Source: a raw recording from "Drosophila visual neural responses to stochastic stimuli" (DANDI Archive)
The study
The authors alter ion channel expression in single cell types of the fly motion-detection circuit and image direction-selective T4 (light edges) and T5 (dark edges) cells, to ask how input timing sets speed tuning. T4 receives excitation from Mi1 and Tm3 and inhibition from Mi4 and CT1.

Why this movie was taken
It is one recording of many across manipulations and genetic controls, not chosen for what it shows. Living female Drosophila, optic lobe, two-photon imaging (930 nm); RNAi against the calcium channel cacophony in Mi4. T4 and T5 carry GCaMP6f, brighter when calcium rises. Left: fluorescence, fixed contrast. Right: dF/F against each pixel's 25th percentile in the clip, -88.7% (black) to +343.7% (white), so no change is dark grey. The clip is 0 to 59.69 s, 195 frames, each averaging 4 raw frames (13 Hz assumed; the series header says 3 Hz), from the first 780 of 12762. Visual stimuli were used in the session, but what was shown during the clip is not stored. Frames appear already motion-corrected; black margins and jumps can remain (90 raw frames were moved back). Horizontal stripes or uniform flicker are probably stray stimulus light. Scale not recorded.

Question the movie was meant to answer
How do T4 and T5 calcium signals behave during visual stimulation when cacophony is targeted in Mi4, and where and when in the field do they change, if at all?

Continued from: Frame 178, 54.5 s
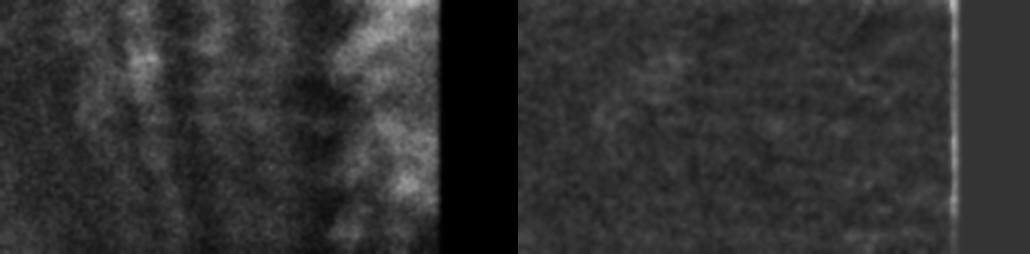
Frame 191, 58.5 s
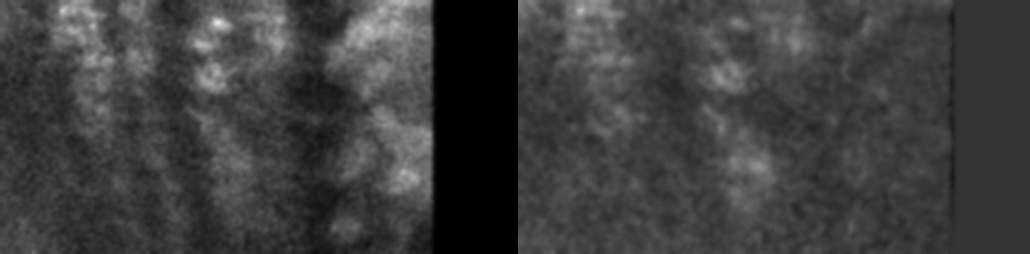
T4/T5 terminals rest for about another second, then pass calcium along the outer and inner bands in parallel, away from the field edge. The faint rise at 54.5 s is gone by 55.1 s, supporting my reluctance to call it a response. The outer band leads near the edge at 56.6 s; by 57.2 s two intense puncta, probably boutons, mark the far end of its active stretch, and a compact inner-band site has joined.

Both sites persist at 57.8 s and dim by 58.5 s, as GCaMP6f rises farther along each band, most clearly in an inner-band patch. The fourth band, nearest the lobed region, joins near the edge and peaks at about 58.2 s, more weakly. Much the same sites lit in much the same order at 8.3–9.2 s. Such a repeat favours a recurring stimulus over spontaneous activity, and the matched progression fits drive crossing successive retinotopic columns. The shift is small, though stray light may explain the broad lift at 58.5 s.

The strip, dominant at 32.6–33.5 s, stays comparatively quiet while the other three bands respond. If the bands are layers, this suggests that direction tuning survives the Mi4 manipulation at least partly, but without the stimulus that is a guess.

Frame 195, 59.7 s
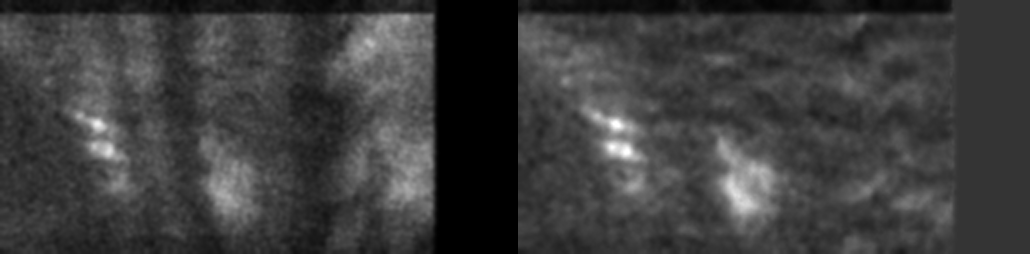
T4/T5 terminals complete the parallel handover along the outer and inner bands, then hold their calcium high at the new sites. The compact inner-band site and the earlier outer-band activity fade by 59.1 s, consistent with calcium clearance after drive moves on, and the fourth band falls with them. Meanwhile the inner-band patch strengthens, and an outer-band site farther along, already raised at 58.8 s, sharpens into two intense puncta by 59.4 s, with a weaker spot beyond. These are probably boutons of one or a few strongly driven columns.

The patch and puncta remain bright at 59.7 s, and most of their apparent further advance matches the tissue shift; the lobed region's ripples are also displacement. Allowing for that shift, the spot beyond the puncta still gains, so the outer band may be recruiting its next terminals.

The strip between the bands stays quiet, extending the selective pairing seen at 58.5 s. Two layers could share drive if T4 and T5 tuning is broad or motion is oblique; oblique motion does activate two layers in other flies (PMC5047565). The clip ends before recovery, so this response's duration, and any Mi4 contribution to it, stays unknown.

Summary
T4 and T5 neurons compare differently timed inputs from neighbouring points in space, and calcium enters their processes when those inputs match their preferred motion. Here GCaMP6f reports brief, local responses in four bands, probably the four lobula plate layers. After early rest, calcium rises in the outer and inner bands from 8.0 s and moves away from the field edge. By 12.6 s the fourth band has joined, and the second band (the strip) then carries activity back toward the edge by 13.8 s. All fall by 14.8 s.

Further responses occur at about 16–20, 22–25 and 26–27 s. At 32.3–33.5 s the strip responds strongly, again toward the edge; inner-band terminals follow at 34.8 s and all four bands near the edge at 37.2 s. Small or motion-blurred responses appear at 42.5, 45–46 and 49–50 s. From 56.6 s calcium advances along the outer and inner bands again. The lobed region, perhaps cell bodies, changes only slowly, by up to about a third. Moving visual drive crossing retinotopic columns probably explains the sequences.

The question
The movie answers this partly. It shows where and when calcium changes: in patches and puncta of the four bands, often passing to neighbouring sites within about a second, with recovery to near baseline (16, 28–32 and 52–56 s). So T4, T5 or both can still respond, and they show no lasting calcium elevation, with cacophony targeted in Mi4.

Four other flies from this dataset, two with the same manipulation and two labelled as genetic controls, are active at much the same clip times, notably around 11–14, 23–26, 32–36 and 45–48 s, and most rest at 29–31 and 53–55 s. Their response traces match this one best at nearly zero delay (correlation 0.54–0.72). The responses are therefore probably locked to a shared stimulus sequence, and brief responses with recovery are not special to the knockdown.

It does not show whether the knockdown changed response size, duration or speed tuning. The stimulus itself and T4–T5 separation are missing, the planes differ between flies, and neither control is an Mi4 driver control. Tissue shifts, worst at 33.8 and 46.8 s, and possible stray light make weak or broad gains unreliable.

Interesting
First, bands combine differently. The outer and inner bands advance together at 8–12 and 56.6–59.7 s, the fourth joining more weakly, while the strip stays quiet for most of that time; yet the strip dominates at 32.6 s, and it pairs with the fourth band at 49–50 s. This could reflect layers with different preferred directions. Moderately sure of the pattern, unsure of its meaning; map the bands with edges moving in known directions.

Second, bands carry activity in opposite directions. The outer and inner bands run away from the field edge, while the strip runs toward it at 12.9–13.8, 16.9–17.8 and 32.6–33.5 s. One other knockdown fly looks similar. Adjacent layers preferring opposite motion would do this, but the strip's weaker late activity at 20.0 and 50 s does not follow the rule. Moderate confidence; map receptive fields, then replay the stimulus with motion tracking in three dimensions.

Third, the lobed region has the brightest resting fluorescence but hardly responds. T4 cell bodies lie beside the lobula plate and send fibres across its strata (PMC6797552), so somata with weak, slow calcium signals are the likeliest reading, though drift in depth or scattered light could produce its slow rise. Confident it responds little, less sure why; identify it with a nuclear or neuropil marker and a z-stack.

